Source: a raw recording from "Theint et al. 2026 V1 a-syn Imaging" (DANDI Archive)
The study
Thy1-jRGECO1a mice were injected in primary visual cortex (V1) with alpha-synuclein pre-formed fibrils, which seed aggregates, or a control solution, and imaged awake through a cranial window over the following months. It asks how cortical alpha-synuclein pathology affects spontaneous and visually evoked neuronal activity.

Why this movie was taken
It is one of many recordings, not chosen for what it shows. Mouse 909, awake and head-fixed, faces a black screen 3 months after injection; fibrils or control is not stated. Upper layers of V1, two-photon. The red calcium indicator jRGECO1a brightens in neurons and their processes when they fire; aggregates are not reported. Left: fluorescence, fixed contrast. Right: same field, dF/F against each pixel's 30th percentile in the clip, 0% (black) to +97% (white), more smoothed, dim pixels damped; faint flickering grain is photon noise. Pixels 1.1 µm. 150 frames, 0 to 59.6 s, 0.4 s apart, each averaging 4 raw frames (10 Hz); an excerpt (raw frames 117-716 of 3000). Frames were rigidly aligned, but motion in depth remains; bleaching is uncorrected. No stimulus events are listed. The view may be rotated or mirrored.

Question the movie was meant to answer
Without a visual stimulus, which cells in this field change in calcium, how often, and are any changes shared between cells?

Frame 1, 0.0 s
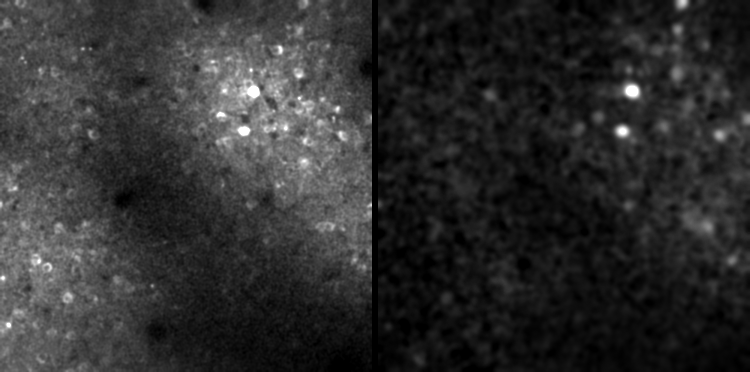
These are upper-layer neurons of awake mouse visual cortex, expressing jRGECO1a from the Thy1 promoter, which in cortex drives expression mainly in excitatory pyramidal cells. When such a cell spikes, voltage-gated channels admit calcium, the sensor binds it and brightens within tens of milliseconds, then fades as calcium is pumped out. In V1 of anaesthetised Thy1-jRGECO1a mice the signal halves in only about 0.1 to 0.2 s (PMC6181368), so at 0.4 s per frame a short burst can come and go within one or two frames, and a longer signal implies continued spiking. Many somata appear as rings because the sensor sits in the cytoplasm and largely spares the nucleus; the haze between them is neuropil, the mesh of dendrites and axons. The dim diagonal band is probably the shadow of a surface vessel, so silence there means little.

With the mouse facing a black screen, activity should come from recurrent cortical circuits, thalamic input and arousal or movement, and the recording asks whether cells fire alone or together. The frame cannot reveal whether fibrils were injected.

The network is now mostly quiet, with sparse activity: two neighbouring somata in the well-labelled patch are far above their own baselines, a body cut off by the field edge above the patch is also clearly raised, and a few others are weakly raised. Whether the pair began firing together is unknown, since their rise precedes the clip.

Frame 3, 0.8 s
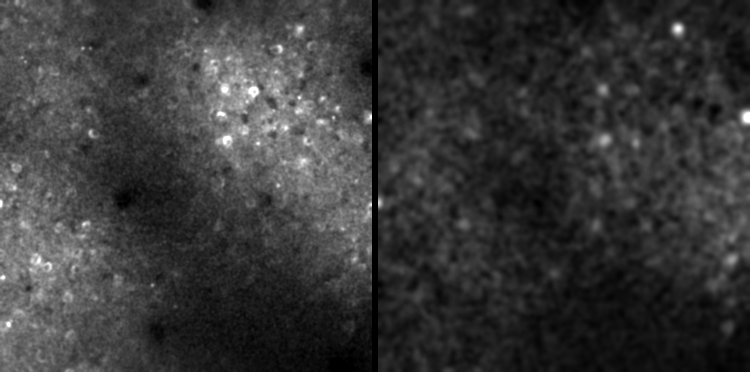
The active pair has stopped firing strongly and is clearing its calcium, while activity shows up in other cells. The upper soma loses most of its signal by 0.4 s, whereas the lower one is still clearly raised then and only reaches its surroundings by 0.8 s, so it probably fired slightly later or longer. Such steep drops fit the fast sensor in this line, and need no movement to explain them.

A soma at the field edge, only moderately raised before, becomes strongly active by 0.4 s and stays so, which suggests continued spiking. Another, beyond the patch, also strengthens over the interval. Two more in the patch end modestly raised, but they also look newly in focus, so firing is uncertain there.

The pair's overlapping activity fits common input but is only one event, and its two members already fade differently. The neuropil brightens broadly, from about 11% to 19% above its own low level, either from weak distributed input or from movement.

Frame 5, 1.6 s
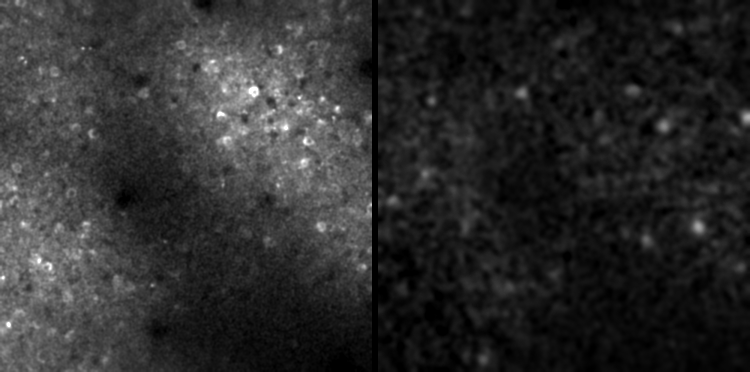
The edge soma is winding down its firing: its signal is still strong at 1.2 s and clearly weaker by 1.6 s, a decline slow enough for this sensor that some late spikes are likely. The active cell beyond the patch falls much faster, to about half its signal within 0.4 s and lower still by 1.6 s. The two patch somata that were modestly raised also fade by 1.2 s, one of them almost disappearing from the fluorescence. A resting neuron can be that dim, so the end of a few spikes explains this as well as passage through focus.

Other somata rise out of step. One in the patch is raised at 1.2 s and stands out more by 1.6 s as the haze fades, and is the better candidate for firing. Below the patch, and at the margin of the shadowed band, separate rings become distinct at 1.6 s. They could be spiking, but several appearing as others disappear also suits a depth shift.

The neuropil's broad rise has reversed by 1.2 s, so it was brief, whether shared input or movement. No clear synchrony among somata is evident.

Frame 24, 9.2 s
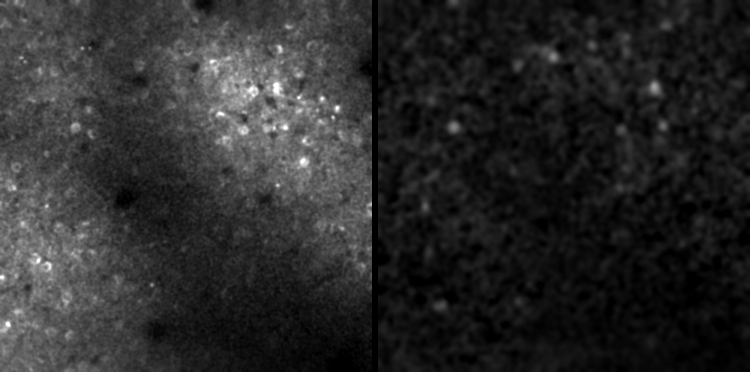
The network keeps firing sparsely, with different cells taking turns and a few repeating. The upper soma of the opening pair fires strongly again at 2.0 s and modestly at 3.6 s, both times without its partner, and a soma at the shadow's margin bursts at 2.4 s; the field is nearly quiet at 2.8 s. At 4.0 s a soma on the patch's inner margin, facing the shadowed band, becomes strongly active almost alone and is near baseline by 4.4 s. It fires again from 7.2 s, peaks at 7.6 s and is fading at 8.0 s. It brightens in place beside steady neighbours, so separate bursts explain it. A cell at the patch's outer side rises modestly at 4.4 to 4.8 s and again at 8.0 to 8.4 s.

At 5.6 s several patch somata rise modestly while neuropil brightens across the field. A stronger case for shared drive follows: at 7.2 to 7.6 s about a dozen somata, mostly in and around the patch, are raised with staggered peaks, three of them very brightly at 7.6 s, and most are quiet by 8.4 s. Single somata across the shadowed band stand out at 6.8 and 9.2 s, suggesting otherwise independent firing.

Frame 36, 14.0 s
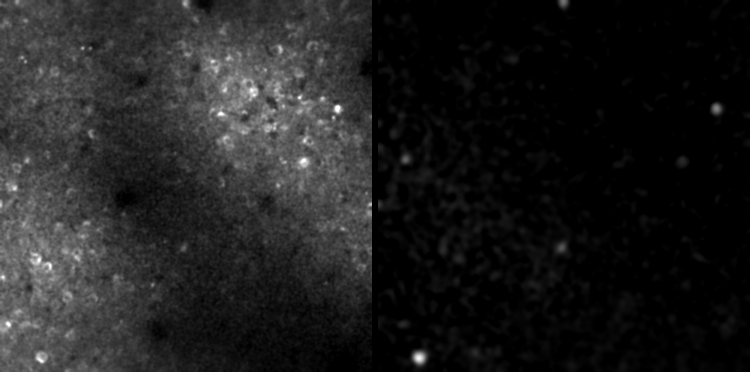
The network still fires cell by cell, and a new neuron joins the strong responders: a soma at the patch's outer lower margin is strongly active at 13.2 to 13.6 s and nearly back to baseline at 14.0 s. It is not the inner-margin cell that fired at 4.0 and 7.6 s, which rises a further time at 12.0 s. The upper soma of the opening pair fires again at 11.2 to 11.6 s, as one at the patch's upper margin rises, and only the latter stays clearly raised at 12.4 s. An outer patch soma is the strongest cell at 12.8 s. A soma across the shadowed band, weakly raised at 10.4 to 10.8 s, is very bright at 14.0 s, probably another burst.

Neuropil and several scattered somata brighten at 12.4 s, and the neuropil has mostly fallen by 12.8 s, another candidate for weak shared input. The patch's more distant outer soma, active at 10.0 and 14.0 s, dips below its reference level at 12.8 to 13.2 s but stays visible beside a steady bright spot. A cell that is raised so often has a reference above its silent level, so the dip probably means silence, and its repeat at 14.0 s is credible firing.

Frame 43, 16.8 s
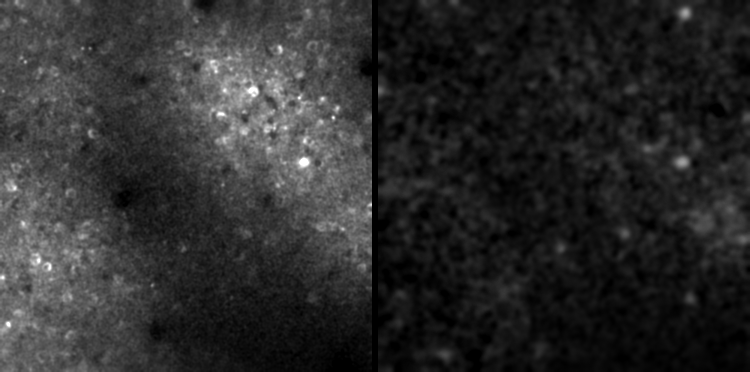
The patch's outer lower-margin soma starts its second strong burst while neuropil brightens around it. It is near baseline at 14.8 s, only slightly raised at 16.4 s and clearly active at 16.8 s, about 3.6 s after its last burst, so it begins to look like a repeater. A soma near the field edge above the patch also appears at 16.8 s, but a single frame cannot show that they share input. At 15.6 s a soma across the shadowed band fires briefly and alone.

The outer patch soma stays high to 14.4 s, then falls within 0.4 s to a low level that it holds to 16.0 s while remaining visible, as expected for a cell that has stopped spiking. The bright soma across the band holds until 14.8 s, weakens at 15.2 s, and then its ring is barely visible. It was equally dim at 12.0 and 13.2 s, before it fired, so a return to rest is a simpler explanation than passage out of focus.

Neuropil rises weakly across the field from about 15.2 s, which could be weak shared input or movement. The neuropil beyond the patch's lower edge, raised from 16.0 s and brightest at 16.8 s, may be locally active.

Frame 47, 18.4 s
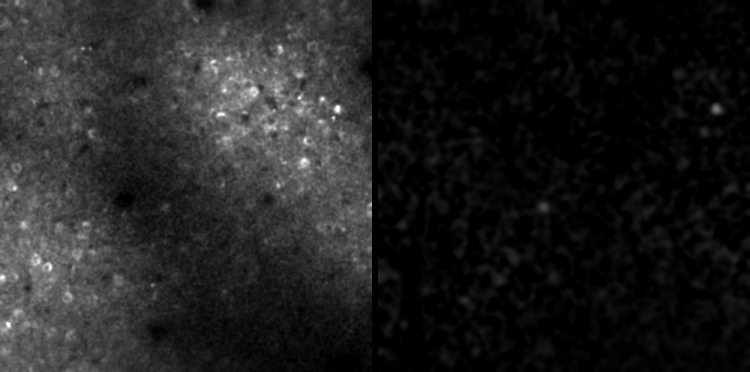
The network drops back to sparse firing as the broad neuropil signal of 16.8 to 17.2 s fades, leaving the field nearly quiet by 18.4 s. The soma at the upper field edge stays strongly active to 17.2 s and is close to baseline by 17.6 s, which suggests a short burst. Across the shadowed band, a soma near the field edge is strongly active only at 17.2 s; it is visible before and after, so a brief burst is plausible.

The patch's lower-margin soma falls at 17.2 s, returns modestly at 17.6 s and fades by 18.4 s. Calcium clearance alone would not rebound, so it either spiked again or briefly left focus. The outer patch soma, still at its low silent level at 17.2 s, then rises clearly at 18.4 s; it was visible in place throughout, so renewed spiking is the better explanation. Below the patch, another soma is raised at 17.6 to 18.0 s. These staggered peaks show little synchrony.

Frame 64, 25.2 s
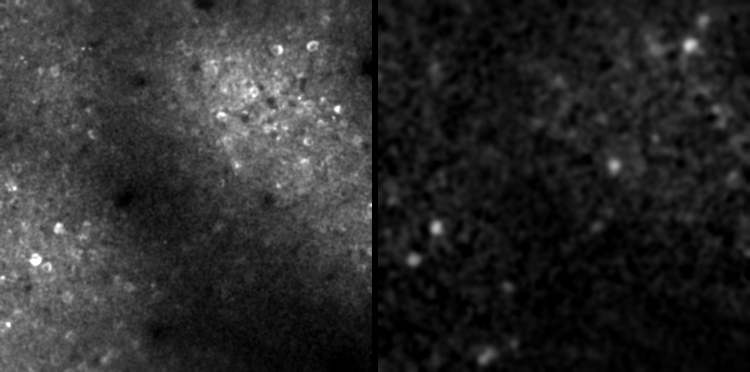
The network moves from a few strong single-cell bursts into a spell of wider activity. At 19.6 s the soma at the patch's lower margin fires strongly, for the third time, while the upper soma of the opening pair, which peaked at 19.2 s, is fading; both are back near baseline by 20.8 s.

The outer patch soma stays raised from 18.4 s, is strongest at 21.6 to 22.8 s and is weak by 24.0 s, before rising again at 24.4 to 24.8 s. It brightens in place among fairly steady neighbours, so prolonged spiking explains it. A soma beside it peaks at 21.6 to 22.0 s.

From 21.6 to 22.4 s up to about thirteen scattered somata are raised together, including cells in and across the shadowed band, a few already weakly so at 20.0 to 20.8 s. This is more than chance overlap would give, so common input or arousal is likely. The field's fine structure also changes from about 21.2 to 22.8 s, with some rings dimming and a process at the field edge appearing, so the tissue probably moved in depth as well, and the weakest cells may only have come into focus.

Across the band, one soma remains active from 22.8 to 25.2 s, suggesting prolonged firing. After a quiet 24.0 s, other somata and the neuropil rise at 25.2 s, possibly with some movement.

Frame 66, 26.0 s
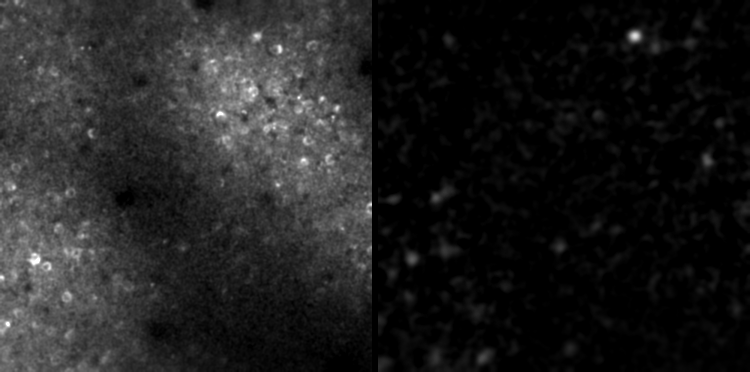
The network's broad signal switches off within one frame while individual neurons keep taking turns. Neuropil is still raised at 25.6 s and collapses by 26.0 s, so this episode lasted about a second at most, either a short pulse of shared input or the end of a movement.

The strong upper-margin soma drops almost to baseline by 25.6 s, as a neighbour along the same margin rises and then strengthens at 26.0 s while the neuropil falls. That opposite timing makes firing likely, although it was barely visible at 25.2 s and may also have moved into focus. At the patch's outer side, another soma peaks at 25.6 s and is fading at 26.0 s, suggesting a brief burst. The soma raised at the patch's lower margin fades and leaves the fluorescence, which again hints at a depth shift.

Across the shadowed band, one soma falls quickly while its bright neighbour stays modestly raised. Several weaker cells join at 25.6 s, but few persist, so synchrony remains unproven.

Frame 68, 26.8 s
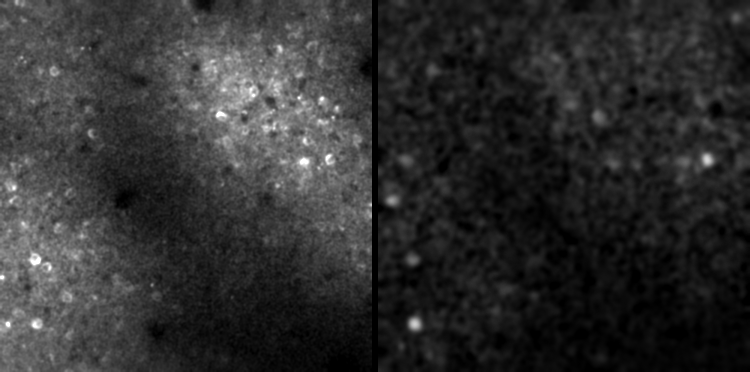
Single-cell activity passes to new neurons as the neuropil signal returns. Across the shadowed band, one soma goes from near baseline at 26.0 s to strongly active at 26.4 s and stays so at 26.8 s, which fits a burst with continued spiking, though its ring also becomes newly distinct. Its bright neighbour stays modestly raised, and another edge soma joins only at 26.8 s. At the patch's outer side, a soma climbs in two steps while staying visible, so building spiking is likely there.

The strong upper-margin soma falls to a faint outline within 0.4 s, about as dim as it was before firing. In this line the sensor can fade that fast, so its burst remains credible.

Neuropil rises slightly at 26.4 s and broadly by 26.8 s, to about 12% above its low level, alongside rises in several patch somata including the lower-margin one. The rings keep their shapes through this rise, so weak shared input is a better explanation than movement. The strong somata began before it, so it did not trigger them.

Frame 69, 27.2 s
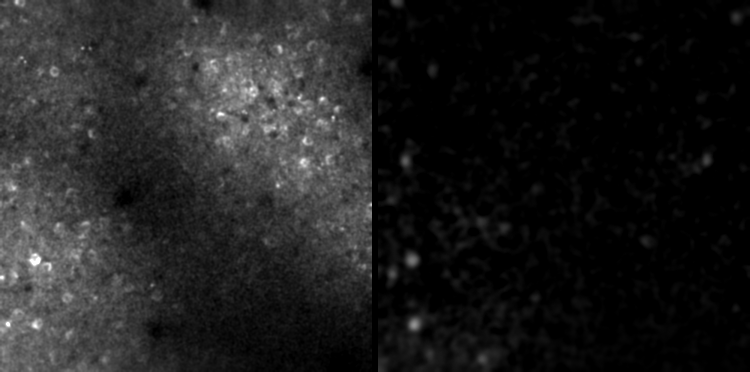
The network's broad signal collapses again within one frame, while two neurons across the shadowed band stay active. Neuropil falls about 12 percentage points across the field, and the patch's outer soma drops from strongly to weakly raised. Ended input followed by fast calcium clearance explains this best: most patch rings keep their shapes and positions through the drop, and those that dim, the outer soma and the one at the patch's lower margin, are cells that had just brightened. A small movement cannot be excluded.

Across the band, the recently recruited soma remains clearly raised, only somewhat weaker, and its bright neighbour stays raised. Both persist through the neuropil loss, so continued firing is likely there, since calcium from a single earlier burst would mostly have cleared. The edge soma that joined at 26.8 s is already near baseline, as expected after a very brief event. Neuropil on this side keeps a faint signal, which could be local activity.

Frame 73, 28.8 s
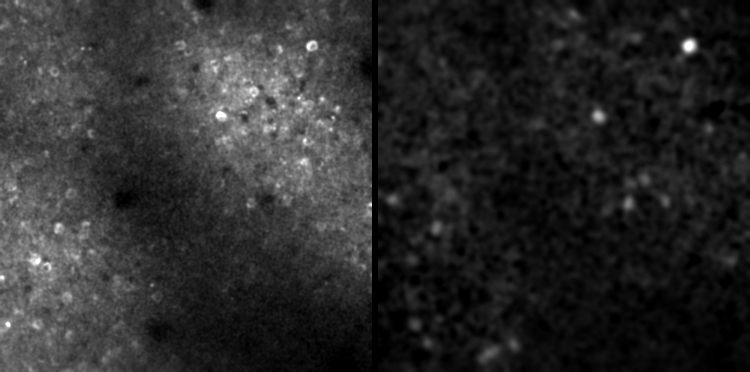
The network passes its strongest firing from across the shadowed band to two patch neurons. The bright neighbour across the band strengthens at 27.6 s, then nears baseline by 28.4 s, consistent with a burst ending and calcium being cleared; the recently recruited soma fades earlier. Another soma there brightens at 28.0 s and stays modestly raised.

A patch soma bordering the band rises at 28.0 s, weakens, then becomes strongly active at 28.8 s. It stays visible throughout, so two spells of spiking are likely. An upper-margin soma, the one that was strong at 25.2 s, jumps from weakly raised at 28.4 s to the strongest response at 28.8 s, too bright for refocusing alone to be a likely cause. Their shared peak could reflect common input, but it is one coincidence with different onsets.

Neuropil rises a little at 27.6 s and more at 28.8 s, with quiet between. The outer patch soma looks dark against it only because that cell has been silent since about 26 s. Rings sharpen below the patch at 28.8 s, so some movement is possible, but weak shared input fits the broad signal as well.

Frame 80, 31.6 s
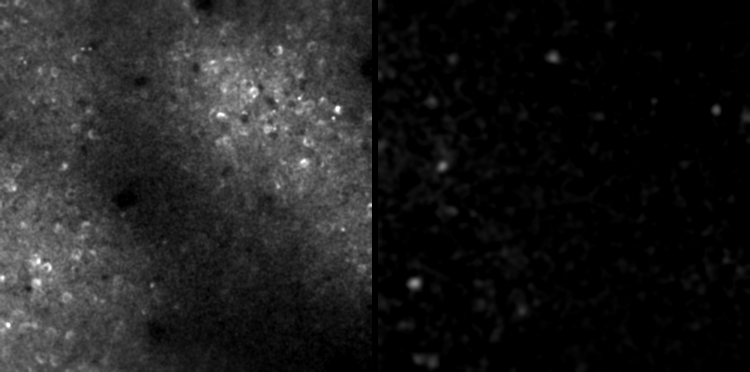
Strong firing moves from the patch to neurons across the shadowed band, where several are active over about a second but peak at different times. The upper-margin soma falls to near baseline by 29.2 s, so its burst was brief. The patch soma bordering the band dips, then fires more strongly at 29.6 s alongside another patch soma; both are near baseline by 30.4 s.

Across the band, the bright neighbour bursts again from 29.6 s, peaks around 30.0 to 30.4 s and is near baseline by 31.2 s, making it another good repeater. At 30.4 s, an edge soma and at least two others are also raised. The edge soma persists to 30.8 s. At 31.2 s different cells take over: two are strongest, a third is clearly raised, and all three belong to the group that rose together at 21.6 s; two are still fading at 31.6 s. This staggered recruitment suggests loosely shared local drive rather than one synchronous volley, with the same cells tending to join.

The field's fine structure changes more between 30.8 and 31.2 s than at any other step, so the tissue probably moved just then and the weaker rises are uncertain. Neuropil, mildly raised on that side at 31.2 s, goes dark across the field by 31.6 s without a similar change, so ended input is the likelier cause of that.

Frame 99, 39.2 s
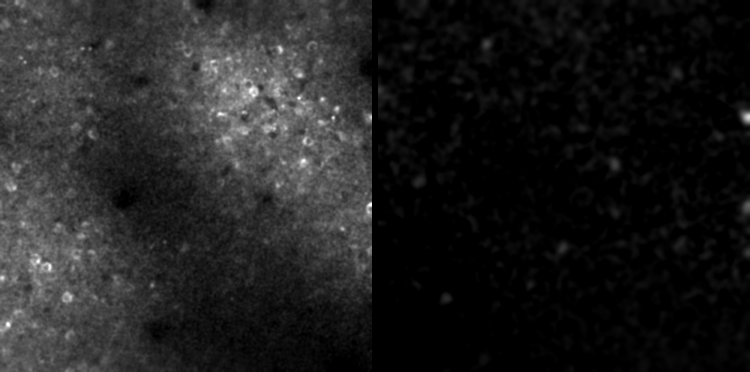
The network keeps alternating brief multi-cell spells with near silence. The patch's lower-margin soma rises moderately at 32.8 s and bursts again from 36.4 to 37.2 s, near baseline between and after. After its bursts at 13.2, 16.8 and 19.6 s it was mostly quiet for about 13 s, so it repeats in irregular clusters.

At 32.8 s it is accompanied by a strong soma near the upper field edge, an upper-margin soma, cells across the band and raised patch neuropil. By 34.0 s almost all are quiet. At 36.8 s its burst overlaps one in a soma across the band that was also active at 31.6 s, with faint field-wide neuropil, but it had begun a frame earlier. Shared drive is plausible, though the partners change.

The outer patch soma, silent since about 26 s apart from weak rises, is raised again at 34.4 to 35.2 s and clearly active at 36.0 s. At 35.2 s a field-edge soma and at least four somata across the band are raised while neuropil is only weakly raised, a better case for local co-activity. A soma inside the vessel shadow is raised from 34.4 to 36.0 s and stands nearly alone at 38.0 s, suggesting independent firing. By 39.2 s a second edge soma is strongly active and the first is weakly raised again, probably a repeat, though alignment is least reliable at the edge.

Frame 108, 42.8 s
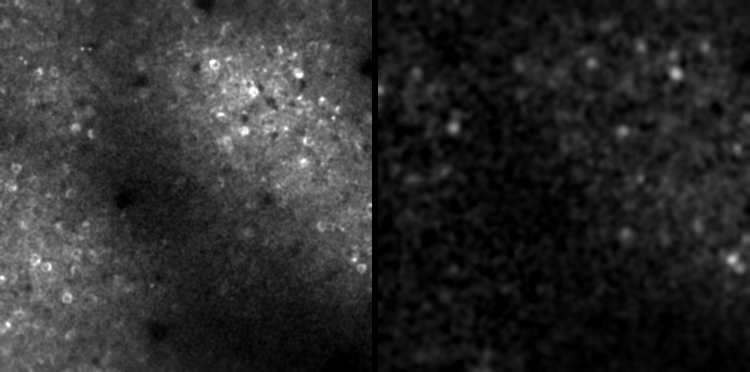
The network runs through another quiet-to-active cycle, and its strongest bursts come from an upper-margin patch neuron and an edge soma. The strong edge soma of 39.2 s is near baseline by 40.0 s, when four somata across the shadowed band are raised together with only faint neuropil. This supports local co-activity on that side, but they fade unevenly by 40.4 s and the field is almost silent at 40.8 s.

At 41.2 s several separate somata rise at once, strongest on the patch's inner side, and most fade by 41.6 s, when a central patch soma and an edge soma across the band remain modestly raised. At 42.0 s the strong edge soma bursts again for a single frame. At 42.4 s the upper-margin soma fires very strongly, and one of the 40.0 s group, bordering the band, bursts again; both had begun to rise at 42.0 s. By 42.8 s the upper-margin soma has lost more than half its signal, as expected for calcium being cleared, while the other fades more slowly. Their common onset could reflect common input.

Several other patch somata, including the lower one of the opening pair, a pair beyond the patch's lower edge and the neuropil then rise by 42.8 s. Shared drive is possible, but newly distinct rings leave movement possible for part of this.

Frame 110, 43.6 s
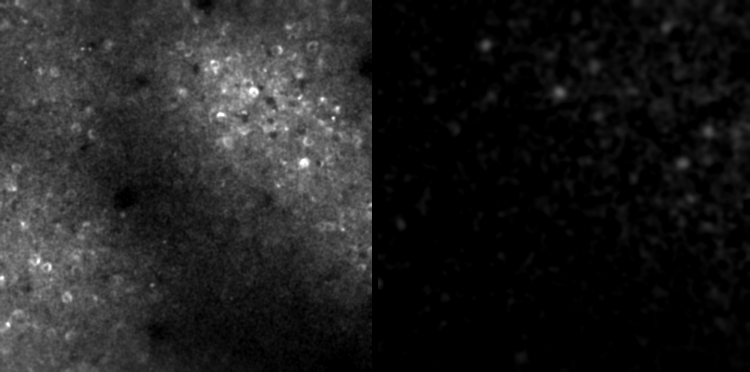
The network's broad signal ends within one frame, leaving a few neurons still active or firing alone. Neuropil collapses by 43.2 s, and the strong upper-margin soma returns to near baseline. The soma across the shadowed band, bordering it, instead fades in steps over the 1.2 s from 42.4 to 43.6 s. The upper-margin cell lost most of its signal in a single frame, so this slower fall probably means spiking that tapered off rather than clearance alone.

The bright soma at the patch's lower margin, the familiar repeater, is modestly raised at 43.2 and 43.6 s while the neuropil is dark. It was already visible at 42.8 s, so renewed spiking is a better explanation than refocusing. An outer patch soma is also raised by 43.6 s.

A central patch soma holds to 43.2 s, then drops as its ring fades. The pair beyond the patch also leaves the fluorescence, while two weakly raised somata, one across the band and one at the patch's inner border, become newly distinct. That exchange allows a depth shift, so their firing is uncertain.

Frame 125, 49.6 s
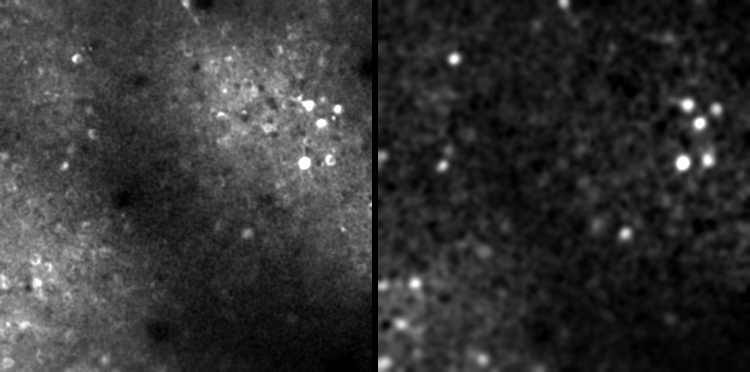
The network breaks out of a long quiet spell into its strongest shared activity so far. From 44.8 to 47.6 s only isolated somata rise, such as one at the patch's upper margin at 45.2 s and one across the band at 47.2 s. At 48.8 s, a patch soma bordering the shadowed band, a far outer patch soma and a bright body with a trailing process at the upper field edge are raised, with local neuropil across the band.

By 49.6 s, five somata on the patch's outer side, including the lower-margin repeater, are strongly active together. Several cells across the band, one inside it and field-wide neuropil join them. The band-bordering soma is already back near baseline, so recruitment is partly staggered. Most of the cells that rose together at 21.6 to 22.4 s are active again, so a recurring group of neurons is probably being recruited by common input, as spontaneous ensembles are in other V1 work (PMC8376248).

The fine structure of the field also takes on the same altered look as at 21.6 s, with some rings dimming and the edge process appearing, so the tissue probably shifted to a similar depth. Refocusing could explain weaker cells, but hardly five such bright somata. The mouse may have moved. Arousal could then contribute, although in darkness V1 excitatory cells were largely unresponsive to running (PMC5030095).

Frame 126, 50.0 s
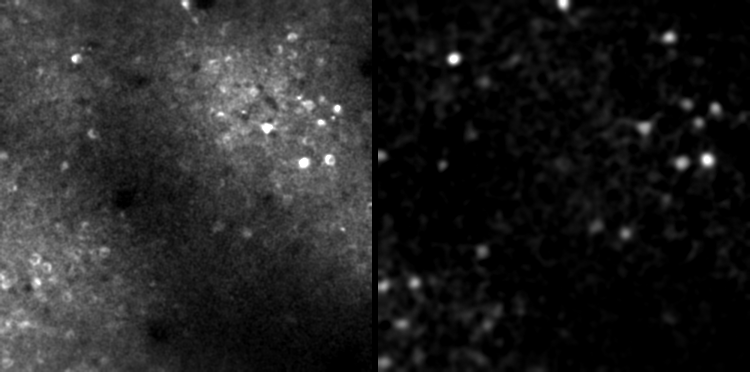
The shared episode is breaking up into individual time courses: neuropil input or activity falls away within 0.4 s, while many of the recruited neurons stay raised. Of the five outer patch somata, the lower-margin repeater and the upper three weaken by different amounts, probably clearing calcium as their spiking slows, while the repeater's neighbour holds near its peak and becomes the strongest of the group, so it probably kept spiking.

Recruitment also continues, as a central patch soma and one near the patch's upper side rise only now, and the body at the upper field edge strengthens. Across the shadowed band, one isolated soma stays strongly active and the edge group declines only modestly, whereas the soma inside the band fades faster, even though the tissue still looks displaced, so its fall was probably the end of a burst.

Somata outlasting the neuropil support real firing at 49.6 s, with common drive and cell-specific timing. The neuropil drops without any change in the pattern of rings, so ended input explains that better than movement. Newly distinct rings, including the upper-side cell's, still make the weaker onsets less certain.

